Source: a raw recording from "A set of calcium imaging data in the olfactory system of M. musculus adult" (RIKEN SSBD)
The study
In vivo two-photon GCaMP imaging of sensory neurons, their axon terminals in olfactory bulb glomeruli, and mitral/tufted (M/T) cells, comparing activity during nasal airflow and during odors at several dilutions.

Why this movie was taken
It is one trial of a concentration series with butyric acid, 'Hex' and blank trials, made to compare responses across odors and dilutions. Here the odor is 'Hex' (hexanoic acid or hexanal) at 1:300, read from the file label. The mouse is tracheotomized, with artificial sniffing at one cycle per 0.6 s (inferred). GCaMP3 (brighter when calcium rises) is in M/T cells, probably their dendrites in glomeruli (inferred). Both panels show the same 509 x 24 µm strip, 0.66 µm per pixel. Top: gray fluorescence. Bottom: dF/F against the 48-53 s mean; black no change, red +30%, yellow +80%, white +150% or more, blue -25%, cyan -50%. The 207 frames, 0.106 s apart, each average 3 scans and cover 48.0-69.8 s of a 73 s recording. Odor time is not recorded; onset near 55 s is inferred from other sampled trials, and offset is unknown. There is no motion or bleaching correction, and detector offset is not subtracted.

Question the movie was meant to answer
Does M/T fluorescence change around the odor period, and if so where along the strip, when, in which direction and for how long?

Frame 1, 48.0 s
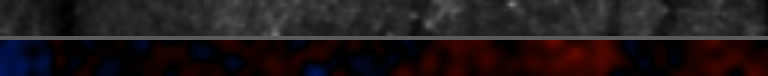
Mitral and tufted (M/T) cells, the output neurons of the olfactory bulb, are being filmed, probably through their apical dendrites. In other work, each such dendrite branches into a tuft within one glomerulus, where axons of sensory neurons sharing one odorant receptor release glutamate onto it. Periglomerular and other interneurons add inhibition, so an odor can raise or lower M/T firing. Spikes and synaptic input admit calcium, which brightens GCaMP3. The indicator reports a fall only when cells are already active, and it smooths fast spiking. Nasal airflow alone can also drive the sensory neurons, so artificial sniffing may give these cells an active baseline. The trial asks how 'Hex' at 1:300 changes that baseline.

The cells are now in the pre-odor period. GCaMP3 labels a mottled neuropil with a few bright spots, perhaps dendrite segments, and darker gaps that may be glomerular borders or vessels. Between two of these gaps, a stretch of about 130 µm sits modestly above its own early mean, while one end of the strip sits slightly below. The stretch is wide for one mouse glomerulus, whose median effective diameter is about 78 µm (PMC12686850), so it could hold one large glomerulus or more than one. Its elevation could be ongoing sniff-driven or spontaneous activity, but a small focus shift or noise could do the same in a single frame.

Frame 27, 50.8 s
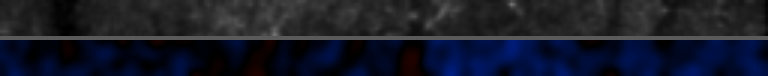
The M/T cells are still at their pre-odor baseline, and that baseline already pulses. The 130 µm stretch rises and falls about every 0.6 s, peaking near 48.1, 48.7, 49.3, 49.9 and 50.4 s, and is below its mean again by 50.8 s. Its swings run from about 3-7% below the mean to 3-12% above it and stop quite sharply at the flanking dark gaps. The period matches the artificial sniff, so airflow is probably making sensory axons release glutamate on each cycle, with calcium rising in the tufts and being cleared between pulses. Sniff-locked M/T calcium without odor is known from other work (PMC7378796).

Both ends of the strip pulse too, slightly more weakly and at one end up to 0.1 s later. The neuropil across one dark gap hardly pulses, although it holds many fine dendrite-like structures. Brain movement in depth with each sniff should disturb that neuropil as well, so it is unlikely to be the main cause, though local movement cannot be excluded. No sustained change has appeared, so an odor response must outlast or exceed these modest pulses to be convincing.

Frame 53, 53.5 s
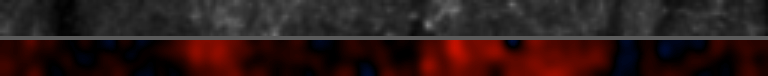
The M/T tufts keep pulsing with the sniff, still before the inferred odor onset, and some pulses now recruit a second territory. The 130 µm stretch peaks near 51.1, 51.7, 52.1 and 52.9 s, sinks to about 9% below its mean at 51.4 and 52.6 s, and by 53.5 s stands about 13% above it, similar to its strongest earlier swing. A separate patch about 35-40 µm wide rises by 10-12% near 51.0 and 53.5 s but by only 2-4% with the peaks between, so it joins some cycles and not others.

A shared sniff-driven burst would fit: sensory axons release glutamate, M/T cells fire, and calcium enters their tufts, with some territories responding less reliably than others. Spontaneous bursting could add to this variation. A common focus shift would not easily make one territory skip cycles, though local movement remains possible. An early odor response cannot be excluded because odor timing was not recorded; persistence over the next seconds would favor it.

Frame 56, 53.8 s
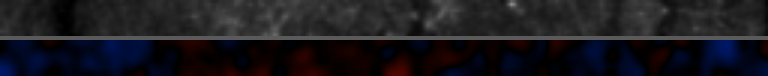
The M/T tufts do not hold their surge, so it was one more sniff-length pulse and not the start of a sustained odor response. The narrower patch has lost most of its rise by 53.6 s, while the 130 µm stretch still holds about half of its own. By 53.7 s the rise is nearly gone from both. By 53.8 s both areas are near baseline, with weak dips toward the two ends of the strip.

A brief sniff-driven burst followed by calcium clearance fits the 0.6 s cycle. GCaMP3 can follow it: at body temperature the protein lets go of calcium with a half-time near 0.13 s, and in beating heart cells its signal decays in about 0.2 s (PMC4630588). A loss over about 0.2 s therefore does not require anything besides calcium. Movement paced by the sniff could still contribute, but the neuropil across the dark gap, rich in fine dendrite-like structures, changes by only a few percent meanwhile.

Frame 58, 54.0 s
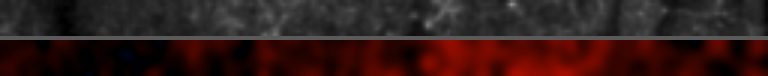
The M/T tufts surge again, most strongly in the 130 µm stretch. From near its mean at 53.8 s, that stretch rises patchily by 53.9 s, then almost throughout to roughly 10-17% above the mean by 54.0 s. Its edge at the dark gap is fairly sharp. Most other neuropil gains less, and the end of the strip that had dipped returns to about its mean.

This peak follows the last by about 0.6 s, one inferred sniff cycle, and continues the rhythm present since the start. Airflow is probably driving sensory axons to release glutamate together, so M/T cells fire and calcium enters their tufts, with the strongest drive in this stretch. A rise within 0.2 s is plausible for GCaMP3. Movement locked to the sniff would share the rhythm, so timing alone cannot settle the cause, but the uneven strength across territories favors local input. The rise still precedes the inferred odor onset and has not yet shown that it lasts.

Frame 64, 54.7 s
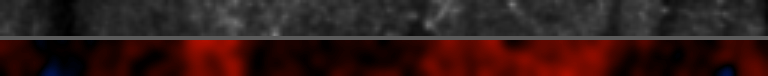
The M/T tufts complete another cycle: calcium signal falls, then rises again in two separate territories. The 130 µm stretch holds its surge to 54.1 s, fades by 54.2 s, and is near its mean by 54.3 s, as is much of the strip. It starts recovering at 54.5 s. By 54.6-54.7 s, it and the 35-40 µm patch noted earlier are roughly 11-15% above their means, while the neuropil between them stays near baseline.

Peaks near 53.5, 54.0-54.1 and 54.6-54.7 s continue the 0.6 s sniff rhythm. The patch gained little at the second peak, so the two territories, perhaps different glomeruli, can vary in how strongly they join each cycle. That selectivity favors sniff-driven input over a common focus shift, which should also disturb the finely structured neuropil between them. The bright dendrite-like spot tends to brighten with the stretch across cycles, as expected if both follow the same input. Nothing has outlasted a cycle, so no odor response is established.

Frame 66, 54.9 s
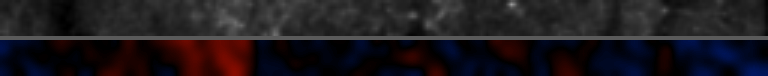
The two M/T territories part ways as this cycle ends: the 130 µm stretch loses its calcium signal while the 35-40 µm patch keeps most of its own. The stretch is already weaker and patchy at 54.8 s and lies around its mean by 54.9 s, when much of the remaining neuropil is slightly below. The patch stays roughly 10-12% above its mean, with a sharp edge on the side facing the stretch and weaker elevation on the other.

After the 53.5 s surge, the patch faded slightly sooner than the stretch, so the order has reversed. A single uniform focus shift does not easily explain that. Sensory axons may be driving M/T tufts in the patch for longer, perhaps within one glomerulus. This close to the inferred odor onset, it could be an early odor response, but about 0.2 s of extra persistence is too short to tell it from a variable sniff-driven burst.

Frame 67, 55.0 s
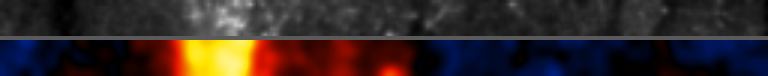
M/T tufts in the 35-40 µm patch now take up calcium far beyond anything in the earlier cycles, and this is probably the odor response beginning. Within about 0.1 s the patch goes from about 10% to roughly 80-110% above its mean across about 50 µm, and the raw GCaMP3 signal brightens clearly, including fine bright spots that may be dendrite segments. A focus shift could hardly produce so large and local a jump.

Such a sharply bounded rise suggests sensory axons converging on one glomerulus, releasing glutamate together so that its M/T cells fire in a burst. Neuropil between the patch and the dark gap gains about 10-20%, perhaps from weaker drive or scattered light, while the 130 µm stretch beyond the gap stays slightly below its mean. The patch's lingering at 54.9 s may have been the first sign, but persistence is still untested.

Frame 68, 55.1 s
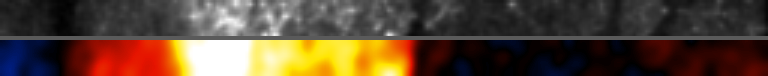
The odor response, as it now appears to be, is recruiting M/T tufts well beyond the first patch. Calcium there climbs further, to roughly 150% or more above its mean. About 0.1 s behind it, the neuropil between the patch and the dark gap jumps from 10-20% to about 60-100%, across some 100 µm. On the patch's other side, about 70 µm of tissue goes from near its mean to roughly 20-35%.

The strong rise stops abruptly at the dark gap, while the 130 µm stretch beyond stays close to its mean, so a common focus shift is a poor explanation. Fine bright structures also brighten in the raw GCaMP3 signal up to that gap, so scattered light, which I suggested earlier, cannot be the main cause there. It could still contribute on the weaker side.

Probably neighboring glomeruli receive different sensory drive, so their M/T cells fire with different latency or strength. Lateral excitation spreading from the patch could also produce this order. Persistence remains untested.

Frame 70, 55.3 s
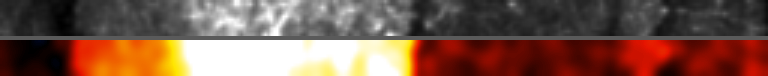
The M/T tufts finish a fast recruitment and then level off: most of the growth comes by 55.2 s, with little more by 55.3 s. The roughly 100 µm neuropil beside the first patch largely catches up, at about 120-150% or more above its mean, and the weaker flank climbs from 20-35% to about 40-60%, stopping sharply at its own dark gap. That edge fits a separately driven M/T territory, perhaps another glomerulus, better than scattered light. Raw GCaMP3 signal also changes little after 55.2 s, so the plateau is not just display saturation; firing may be settling or the indicator nearing its limit.

The 130 µm stretch rises only about 10-15%, within its earlier swings and when its next cycle was due, so sniff drive or a focus shift could explain it. Beyond its far gap, a compartment about 35 µm wide reaches roughly 25-30%, perhaps a weaker, later odor response. Its persistence past this cycle remains untested.

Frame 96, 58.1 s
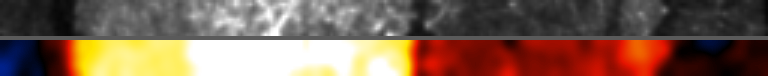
The M/T tufts now show that their response is sustained: about 3 s, or five sniff cycles, after onset, calcium is still high and pulses in every territory about every 0.6 s. The flank grows over the first four sniffs, from about 50% at 55.2 s to peaks of 97, 115 and 122% by 57.0 s, with troughs near 65-75%. In the main 150 µm region the peaks stay near 150% or more, but the patch's troughs deepen from about 140% at 56.0 s to 110% at 57.8 s. Sensory axons are probably releasing glutamate on each sniff, with GCaMP3's decay partly bridging the cycles. Growth over successive inhalations is known for glutamate input to these tufts (PMC8059884).

The 130 µm stretch joins late. Its peaks climb from 13% at 55.3 s to 30, 39 and 43% by 57.1 s, clearly beyond its pre-odor swings, and it falls to about 12-18% between them, as at 58.1 s. The 35 µm compartment cycles mostly between 20 and 50%, so both respond more weakly. The flank peaks about 0.1 s before the stretch on each cycle, so territories follow slightly different sniff phases, which a common focus shift would not produce. Dips at the strip's ends come and go, so sustained inhibition is not established.

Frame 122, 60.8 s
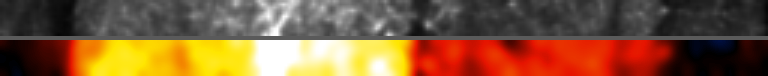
The odor response in the M/T tufts is weakening slowly but not ending, and each sniff still renews it. The flank's peaks decline from about 125% at 58.2 s to 105% at 60.6 s. The patch, although first to respond, now loses most between sniffs: its peaks ease from about 150% to 130% while its troughs deepen from about 100% to 75%. The neuropil beside it holds better, with peaks near 145-150% and troughs falling from 130% to 110%. At 60.8 s the patch is between pulses, so the strongest signal lies within roughly 30 µm around the bright dendrite-like structure. Continued pulses mean sensory drive persists, perhaps reduced by receptor adaptation or inhibition of axon terminals. Bleaching would not single out the patch's troughs.

The 130 µm stretch keeps pulsing too, from about 14-18% up to 35-41%. Its peaks follow the flank's by about 0.1 s, so it shares the sniff rhythm with a small delay and does not oppose the main region. The 35 µm compartment follows a similar rhythm, but its peaks fall from about 54% to 33%, faster than the stretch's, so its drive seems to fade separately.

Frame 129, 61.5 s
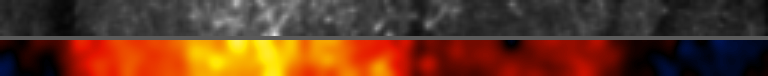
The M/T response is now declining clearly, and its territories decline out of step. On the sniff that peaks near 61.1-61.2 s, the first-responding patch rebounds from about 67% to 140% above its mean, stronger than on the sniff before, with brighter fine structures in the raw GCaMP3 signal. The flank reaches only 80%, against 105% before, and the 100 µm neuropil beside the patch only 95%, against about 145%. Sensory drive therefore probably still arrives in the patch while it is failing in its neighbors, so the patch and this neuropil, which I had grouped as one region, respond separately.

By 61.5 s the patch is near 70%, the neuropil mostly 40-65% and the flank just under 40%, the lowest since the plateau. The 130 µm stretch peaks near 37% at 61.2 s, then falls to about 15%. The 35 µm compartment barely joins that pulse and returns almost to baseline, so it does not simply follow the stretch.

Weakening input or odor offset could explain this. The strip's ends dip at about 61.0 and 61.5 s in their usual sniff rhythm, so part of each trough is simply the cycle, and the next cycle must show whether the loss holds.

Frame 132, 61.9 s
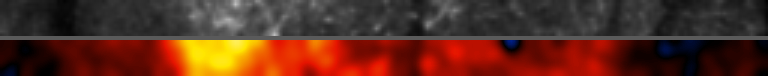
The M/T response is contracting toward the patch that responded first, because the tufts around it keep losing calcium while the patch regains some. The flank falls steadily from just under 40% to about 15% above its mean by 61.9 s without the pulse now due, and the 100 µm neuropil, including the bright dendrite-like structure at its patch side, drops to about 15-45%. The patch climbs from about 70% to 80-100% by 61.8 s, then eases slightly.

The patch's new peak comes about 0.6 s after its last, one sniff cycle. Its sensory axons probably still drive its tufts, perhaps because residual odor remains above their receptors' threshold, while input to the neighbors has weakened or is being inhibited. The flank's smooth fall, with a time constant of roughly 0.3-0.4 s, looks like calcium being cleared once drive stops. A common focus shift cannot explain opposite changes across such sharp borders.

The 130 µm stretch dips, then returns to about 20% at 61.9 s with the sniff. The 35 µm compartment stays near baseline. Odor offset is plausible but unproven.

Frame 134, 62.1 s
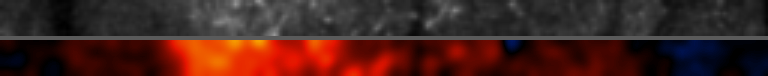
The M/T tufts enter another trough, and the patch that had been regaining calcium now loses it too. By 62.0 s the patch falls to about 60% above its mean, and by 62.1 s to about 45%. Its raw GCaMP3 signal dims as well. The neuropil directly beside it loses little and stays near 25-40%, so the contrast between them shrinks. The 130 µm stretch drops from about 20% to 10%, and the flank to nearly baseline.

The patch's tufts are probably between sniff-driven bursts, with calcium being cleared. Halving in about 0.3 s is within reach of GCaMP3, whose signal decays in about 0.2 s in beating heart cells (PMC4630588), so no movement need be invoked. The flank, by contrast, has missed a pulse and continues down, as expected if its input has stopped. The end beyond the 35 µm compartment dips slightly below its mean, after dips near 61.0 and 61.5 s. That rhythm is the sniff cycle and does not indicate new inhibition. The patch's next peak will show whether drive remains.

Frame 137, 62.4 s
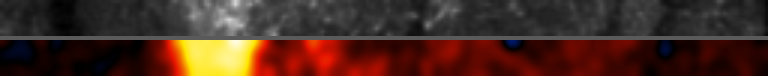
M/T tufts in the patch fire another strong burst, answering whether their drive remains: it does, and now almost only there. The patch holds near 45-50% above its mean through 62.2 s, jumps to roughly 80-100% within about 0.1 s, and reaches about 90-120% by 62.4 s across some 45-50 µm. Its fine structures brighten in the raw GCaMP3 signal. The neuropil directly beside it keeps fading, to about 15-30%, and the flank stays near baseline.

Peaks near 61.1, 61.8 and now 62.4 s fit the 0.6 s sniff cycle. Sensory axons of one glomerulus are probably still releasing glutamate on each sniff, while the neighbors' input falls below threshold or is inhibited. The burst far exceeds the patch's pre-odor swings of up to 15%, so residual or continuing odor is likelier than airflow alone. The 130 µm stretch falls to near its mean, then regains only about 10%, and the strip's ends largely recover, which is the same size as their pre-odor sniff pulses.

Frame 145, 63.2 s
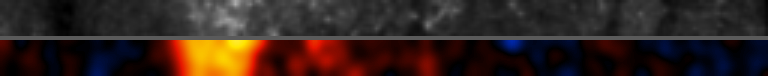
M/T tufts in the patch complete another full cycle at undiminished strength, so their drive has become steady and is no longer fading. The patch holds about 80-110% above its mean at 62.5 s, drops to about 50% by 62.7 s, regains 90-120% by 62.9-63.0 s, then eases to about 60-70% by 63.2 s. Both peak and trough match the previous cycle, and the peaks remain about 0.6 s apart. Sensory axons are probably still releasing glutamate on each sniff, with incomplete calcium clearance and GCaMP3 decay keeping the trough elevated.

The fall at 62.7 s coincides with dips in the 130 µm stretch and at both ends, as expected when all share one sniff rhythm. However, the patch starts recovering at 62.8 s, while the stretch waits until 62.9 s, so the patch leads, which favors real local input over a common movement.

The neuropil beside the patch stays near 10-30% with little cycling, perhaps from slow clearance or weak drive. The flank hovers at or slightly below baseline, too weakly to establish inhibition.

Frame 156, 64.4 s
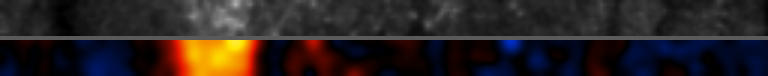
M/T tufts in the patch keep cycling at nearly full strength while the neighboring neuropil loses most of its remaining response, leaving activity almost confined to one probable glomerulus. The patch climbs to about 85-105% above its mean by 63.6-63.7 s, drops to about 50% at 63.9-64.0 s, rebounds to 90-110% at 64.2 s and eases to 55-75% by 64.4 s. Its sensory axons probably still release glutamate on each sniff, more than 9 s after response onset. Continuing or residual odor may still be enough for this input, unless the local circuit itself is prolonging the response to each sniff.

The neuropil beside the patch falls from 10-30% to mostly near baseline, apart from a small focus near 15-25%, probably as calcium clears after its drive has faded. The 130 µm stretch rises at 63.7 s and dips at 64.0 s with the patch, by about as much as before the odor, so shared sniff drive suffices. Its dendrite-like spot stays below its mean throughout, more like a lasting local focus drift than proven inhibition.

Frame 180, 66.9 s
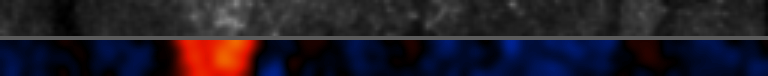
M/T tufts in the patch are still being driven about 12 s after response onset, but calcium now falls further between bursts. The patch peaks at about 80-85% above its mean at 64.7-64.8 s and 70-75% at 66.5-66.6 s, against 95-105% earlier. Its troughs reach about 33-35% at 65.7-65.8 s and 34% at 66.9 s, down from about 50%, and the raw GCaMP3 signal dims in both. The spacing still fits a 0.6 s cycle. Probably the sensory axons release less glutamate per sniff as odor clears or receptors adapt, although bleaching or focus drift could contribute.

The 130 µm stretch pulses at its pre-odor size, about 4-7% up at 64.8, 65.5, 66.1 and 66.6 s and 5-8% down between. At 65.2 s it is still below baseline while the patch is already climbing back to about 60%, so the patch leads and a shared focus shift cannot explain its whole waveform. The neighboring neuropil and flank stay near baseline or weakly below it, so their responses have ended, with no convincing inhibition.

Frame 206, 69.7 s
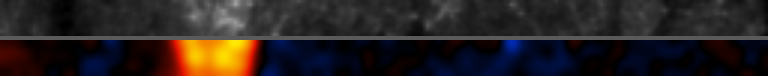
M/T tufts in the patch are still being driven almost 15 s after response onset, and their drive has levelled off instead of continuing to fade as I suggested at 66.9 s. The patch peaks at about 66-78% above its mean on each sniff, as at 68.3 and 69.6 s, with raw GCaMP3 structures brightening. It is down at about 30-35% at 66.9, 68.7 and 69.3 s, times that fit multiples of the 0.6 s cycle. Sensory axons of one glomerulus are probably still releasing glutamate on each sniff, perhaps because residual odor still exceeds their threshold, or because local circuits prolong the response.

The 130 µm stretch dips roughly 6-10% in the same troughs and returns near baseline between them, close to its pre-odor sniff pulses. Its late mean drifts slightly down, and it drifts down similarly in a blank trial, so sustained odor inhibition is not shown. Its dendrite-like spot mostly stays lower.

The neighboring neuropil and flank, strong responders for several seconds, remain near baseline. The odor response was thus broad at first, then confined to one probable glomerulus, whose recovery this recording does not capture.

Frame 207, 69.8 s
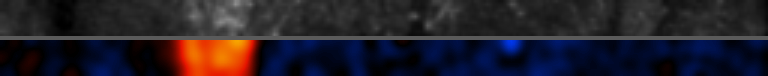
The M/T tufts in the patch are leaving their last recorded burst, and the movie ends with them still well above their pre-odor level. In about 0.1 s the patch falls from about 65% to 45% above its mean, and its borders stay sharp. Calcium is probably being cleared between sniff-driven bursts, as in every earlier cycle.

Most other neuropil slips weakly below its mean at the same moment, including both ends of the strip, where slight elevations vanish. These losses of a few percent match the sniff rhythm present since before the odor, and bleaching could lower the late baseline. They do not show inhibition.

The trial therefore shows a clear local increase starting near 55.0 s: several territories respond for seconds, pulsing with the sniff, but only one probable glomerulus stays active for almost 15 s. Without the odor timing, continued odor, lingering odor and prolonged circuit activity cannot be separated.

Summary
Sensory axons release glutamate onto mitral/tufted (M/T) tufts, probably within glomeruli. Firing and synaptic input raise calcium, which brightens GCaMP3, while interneurons can limit it. From 48.0 to 54.9 s the 130 µm stretch pulses every 0.6 s, by about 5-13%, fitting sniff drive by airflow; the patch joins only some pulses. At 55.0 s a 45-50 µm patch jumps to 80-110% above its mean. By 55.3 s the adjoining 100 µm of neuropil reaches 120-150% or more and the flank about 50%. Over the next sniffs the flank's peaks grow to about 120% and those of the stretch beyond the dark gap to about 43%, and every territory keeps pulsing at 0.6 s. The response weakens from about 58 s and from 61.3 s collapses onto the patch, as the neighbors lose drive or are inhibited. The patch keeps pulsing to the end, latterly between about 30 and 75%. Its axons are probably still driven on each sniff.

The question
The movie answers most of this. M/T fluorescence rises in sharply bounded territories from about 55.0 s (compare 54.7 and 58.1 s). The neuropil and flank respond for roughly 6-7 s and fade mostly by 62-64 s, whereas the patch stays elevated for almost 15 s (62.4 and 69.8 s), so its full duration is not captured. The stretch and the 35 µm compartment respond more weakly, averaging about 25-30%. No convincing sustained decrease appears. The odor link is supported by other trials: in a blank, the patch, flank and neuropil stay within about 20%, while 'Hex' at 1:2700 gives almost the same map, order and persistence. At 1:2700 of butyric acid the patch and flank stay nearly silent. In that blank the far end of the strip rises by up to 33% from about 55.2 to 61.3 s, perhaps residual odor or altered airflow, so the delivery window was probably similar and the patch's late activity probably follows odor offset. Odor timing is still unrecorded. Uncorrected motion, bleaching and detector offset limit exact amplitudes, and the display tops out near 150%.

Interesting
1. The first-responding patch also stays active longest, pulsing at 0.6 s, and does so again at 1:2700. Its receptor may be the most sensitive to this odor, with residual odor sustaining it, or local circuits may prolong firing; in other work some glomeruli keep receiving glutamate after odor offset (PMC8059884). Persistence is certain to the end of the recording; the cause is not. Record odor concentration and axon-terminal calcium, and test weaker dilutions.

2. The neuropil follows the patch by about 0.1 s, one frame, in both 'Hex' trials, and the flank leads the stretch by about 0.1 s on each sniff. This could be different receptor latency or lateral excitation. The order is fairly sure, the mechanism unknown. Image faster over repeated trials, and stimulate the patch's sensory axons alone.

3. Before 55 s the stretch pulses with every sniff, as it does in the blank, yet its odor response is weak; the neuropil beside the patch hardly pulses, by about 1%, yet responds strongly. Airflow drive and odor tuning may be separate properties of a glomerulus. I am fairly sure of the contrast, less of its neural origin, because sniff-locked local movement is not excluded. Compare airflow pauses and other odors, with a calcium-insensitive reference dye.

